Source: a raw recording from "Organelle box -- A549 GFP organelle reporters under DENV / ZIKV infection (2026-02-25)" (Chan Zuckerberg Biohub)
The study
Live A549 human lung adenocarcinoma cells, each well carrying one GFP-tagged organelle marker, were imaged in 3D every 6 h on a spinning-disk confocal under four conditions: two uninfected replicate wells, Dengue virus and Zika virus. Filming began a few hours after virus was added to the infected wells; no dose is given.

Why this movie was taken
It is one field of an uninfected control well (B3), one of 17 uninfected fields filmed with this marker, for comparison with 9 Dengue and 8 Zika fields. Left panel: GFP-tagged NCLN, a marker for endoplasmic reticulum, as a maximum projection that may not span the cells' whole depth. Right panel: label-free phase of the same field, one plane. 0.352 µm per pixel. Only 4 frames, at 0, 6, 12 and 18 h after the first, so cells can move, divide or detach unseen between frames. Fluorescence is reduced in size and shown at gamma 0.7 with fixed contrast; the brightest parts can saturate. Bleaching, drift and focus are not corrected. Nobody chose this field for what it shows, and it may be uneventful.

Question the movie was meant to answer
In cells without virus, what do the NCLN-GFP signal and the cells' number, shape and arrangement look like over 18 h, and does anything change?

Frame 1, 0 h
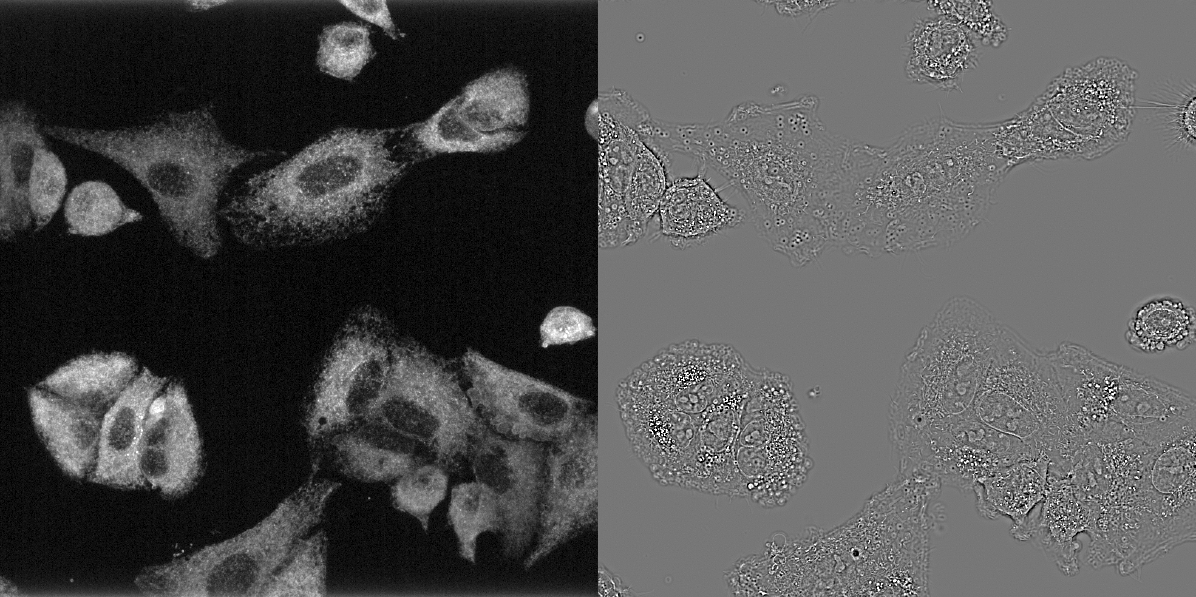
These are A549 cells, a lung adenocarcinoma line with epithelial features that grows as islands and migrates where there is free surface. NCLN (nicalin) is an ER membrane protein. Other work places it with TMEM147 and NOMO in a complex that joins the Sec61 translocon and helps make multi-spanning membrane proteins [PMC7505659], so its GFP tag should report the ER membrane that carries this machinery, though not how busy it is. Dengue and Zika make their polyprotein and remodel membrane at the ER; this uninfected well shows how much ER and cell shape vary without them.

The culture is sparse, with a tight island, a looser cluster, a chain of elongated cells and several compact cells. NCLN-GFP fills the cytoplasm and leaves the nuclei dark. In flat cells the ER is dense around the nucleus and thins into a lacy network at the margin, as expected where sheets give way to tubules. Compact cells look brighter, probably because more ER is stacked in their depth, although expression may also differ. One island cell is probably binucleate: phase shows two outlined nuclei side by side, the NCLN-GFP around them has no seam, and a saturated NCLN body several micrometres long lies beside one nucleus. Small puncta line its border with the next cell. Round refractile beads, blebs or vesicles, stud the rim of the island and of the isolated compact cell. The rounded cell at the field's edge has radiating fibres, suggesting it has retracted from a spread state, for mitosis or through weakened adhesion.

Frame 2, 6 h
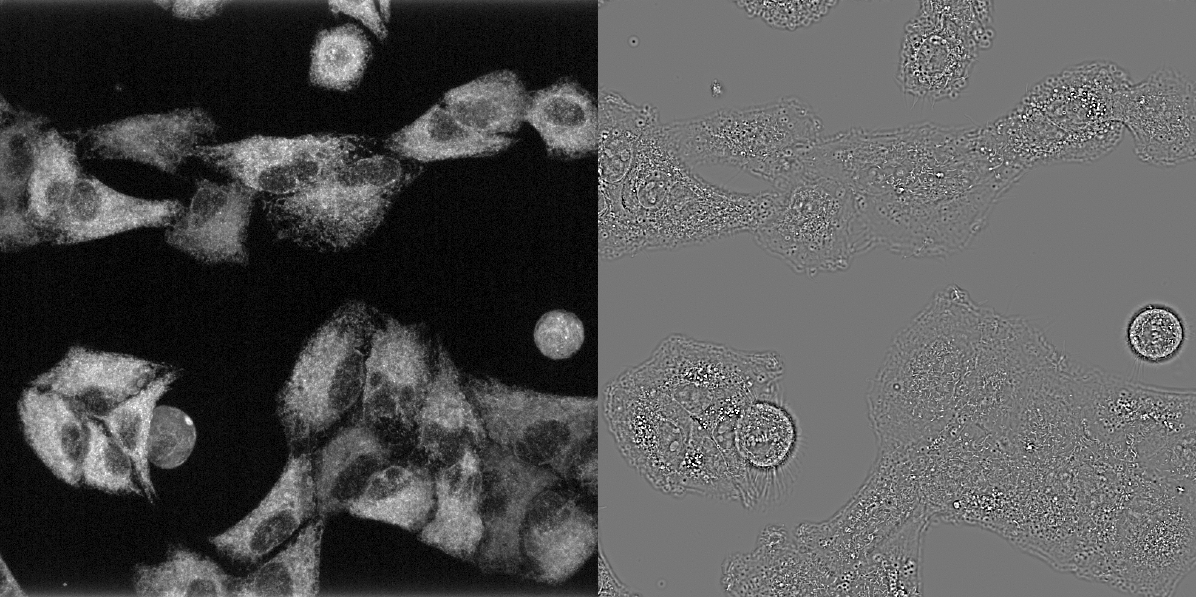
The uninfected culture is proliferating and spreading. Two cells are now in mitosis: the island cell that has become a sphere anchored by retraction fibres, and the isolated cell, whose beaded rim has become smooth. In phase each holds a bar of short stripes across its middle beside a clear zone, as expected for a metaphase plate seen edge-on, although no DNA marker confirms it. In the island sphere NCLN-GFP is about 15% dimmer around the bar, which fits the membrane-poor zone known to surround mitotic spindles [PMC9066052]. A small saturated NCLN body at its rim suggests it is the earlier cell with two nuclei. This sphere is dimmer than its neighbours, perhaps because the projection misses part of its depth, so compactness alone does not guarantee brighter NCLN.

Other divisions have probably finished unseen. The island's central cell has given way to two cells, each with a nucleus. In the chain, the large dim cell has been replaced by two smaller, equally dim ones, and the cell with the lacy margin, which had one nucleus, now shows two within a similar area. A neighbour crawling in is the alternative.

The compact cells beside the chain and under the looser cluster have been replaced by flat, polarised ones, and the cluster has closed its gaps. A flat cell sits where the rounded edge cell was, so that cell or its progeny has probably respread. Cells now cover about 39% of the field, up from 32%.

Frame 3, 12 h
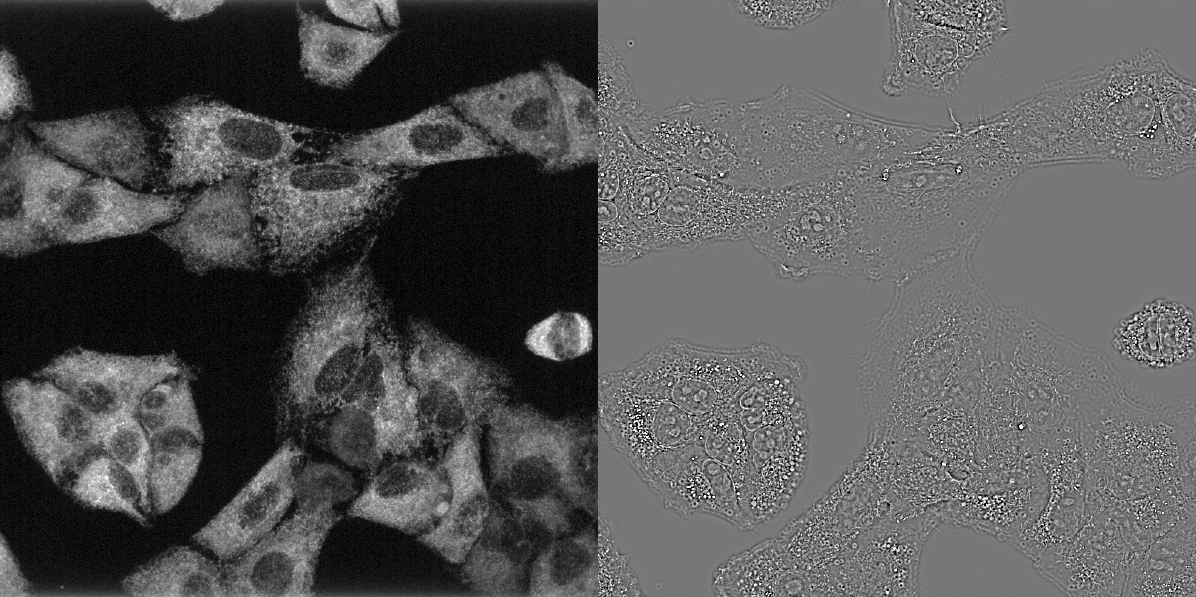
Both cells that looked mitotic at 6 h now show interphase nuclei, so they have left mitosis. In the isolated cell, phase shows two nuclei with nucleoli pressed against a thin shared line. NCLN-GFP falls to about half in two adjacent troughs, with a weaker NCLN line between them and thick ER at the two far ends. It is either a pair of daughters still pressed together or one binucleate cell. It has regained its beaded rim without flattening.

Flat cells occupy the island sphere's place. One has two small nuclear profiles and the other a lobed nucleus, so a binucleate parent may have shared its chromatin irregularly. A faint NCLN crescent beside one of the small nuclei is much dimmer than the sphere's bright body and need not be the same structure. The daughters have respread within the island, which now appears to hold six cells.

The control cells also keep migrating and making contacts. In the chain, the two nuclei that lay side by side now sit in separate cells that have shifted apart, each with a lacy thin margin, as expected of sisters from the division inferred earlier. The loose cluster has sent a tapered protrusion to the chain; phase shows their thin edges meeting, with NCLN reaching only partway, as expected if actin leads the lamella and ER follows. The dim chain cells remain dim, which favours lower marker expression. Cells now cover about 48% of the field.

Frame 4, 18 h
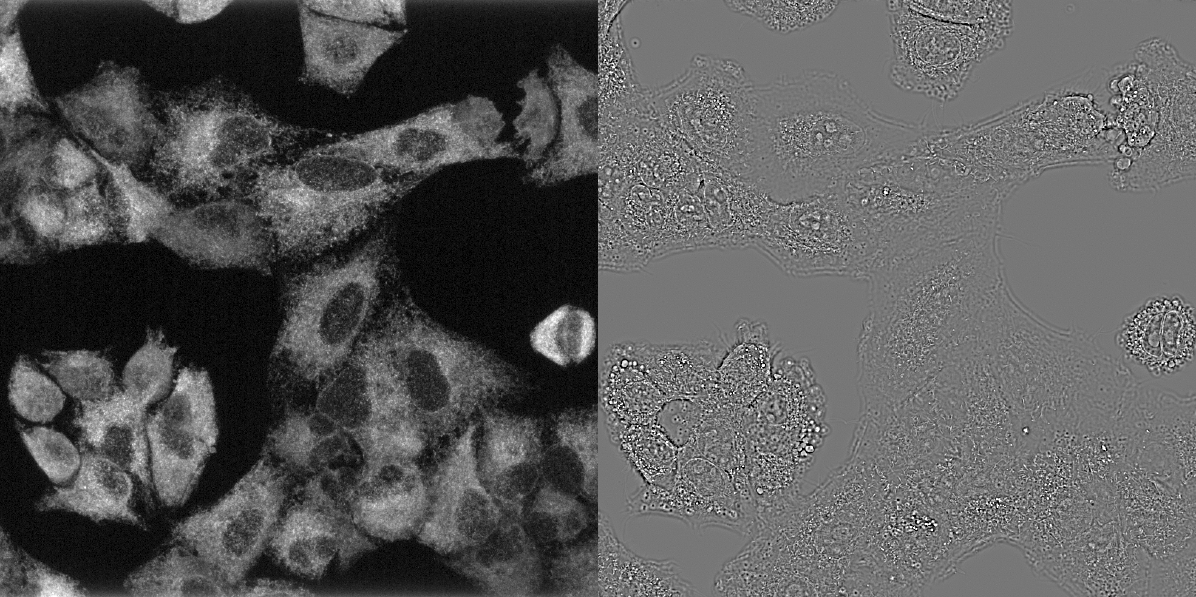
The island is probably dividing rather than simply contracting. Where single left-hand and upper cells stood at 12 h, each with one nucleus, there are now two pairs of compact bodies: two smooth ovals of similar size, and two dimmer bodies, one tapering to a frayed tip with retraction fibres. Within each pair the summed NCLN-GFP is nearly equal, as expected of sisters that have not yet respread, and the island now appears to hold eight cells. Gaps free of ER have opened between them while phase shows the group keeping much of its outer footprint. No cleavage was seen, so contraction by tension, weakened adhesion or stress remains possible. The beads along one flank are not new; the island's rim has carried them since 0 h.

Near the chain's far end, the wedge-shaped cell with its large nucleus has gone. In its place two equally dim bodies, with no clear nuclei, face each other across a gap with serrated margins, joined in phase by a narrow bridge amid blebs. Late cytokinesis fits best, but a damaged or retracting cell would also leave blebs and torn edges.

The cluster's protrusion has widened into a flat cell bridging to the chain, its ER spread around an oval nucleus. The isolated pair or binucleate cell keeps its two nuclei, beaded rim and compact shape, so failure to flatten has lasted at least 6 h. Cells now cover about 53% of the field.

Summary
A549 cells in this well proliferate, migrate and spread while their ER rearranges with the cytoplasm. NCLN-GFP marks ER membrane; from other work, nicalin belongs to a translocon for multi-spanning proteins [PMC7505659]. At 0 h the culture was a sparse mix of flat and compact cells, with ER dense around nuclei and lacy at thin margins. By 6 h several compact cells had been replaced by flat ones, three cells had probably divided, and two spheres held plate-like bars in phase, so they were probably in metaphase. By 12 h both had left mitosis: the island sphere's place held flat cells, and the isolated one showed two nuclei. The cluster had reached the chain. By 18 h that bridge was broad, two island cells had probably become two pairs of compact daughters, and the chain's wedge-shaped cell had given way to two facing bodies with blebs, probably in late cytokinesis. No cleavage was caught, but repeated one-to-two replacements support proliferation as well as motion.

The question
The movie answers this partly. Without virus, NCLN-GFP stays cytoplasmic and excludes interphase nuclei, with no culture-wide redistribution; its density follows cell shape, and its brightness varies between cells throughout. NCLN-positive area rises from about 32% of the field to 39, 48 and 53%, and two other uninfected fields rise similarly (about 35 to 57% and 34 to 58%). Mean brightness over cells changes little, but it cannot be read as NCLN amount, given thickness, saturation and uncorrected bleaching. The island goes from four cells to about five, six and eight. Overlap, traffic across the field edge and 6 h gaps prevent a firm count for the whole field. Rounding, beaded rims and compact, separated bodies occur here without virus and, at least in part, belong to division.

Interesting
1. The isolated cell is a smooth sphere with a plate-like bar at 6 h, then compact and beaded with two nuclei at 12 and 18 h. It left mitosis but did not flatten. Whether it is two sisters or one binucleate cell is unclear; another uninfected field has a similar isolated two-nucleus body. A membrane marker, a DNA dye and 5-minute imaging would decide.

2. The binucleate island cell at 0 h carries a saturated NCLN body; the sphere that probably derives from it has a smaller one at 6 h, and one successor only a faint crescent at 12 h. Mitosis may reorganise a stack of ER, or a tag aggregate may break up. A sphere in another uninfected field has a bright NCLN cap. Confidence is low, because continuity is inferred. Faster 3D imaging, a second ER marker and electron microscopy would test it.

3. Two island cells seem to divide in the same 6 h, after the central one and the sphere. Shared timing, chance or a contraction that only resembles division could explain it. A DNA reporter, a viability dye and many islands would separate these.

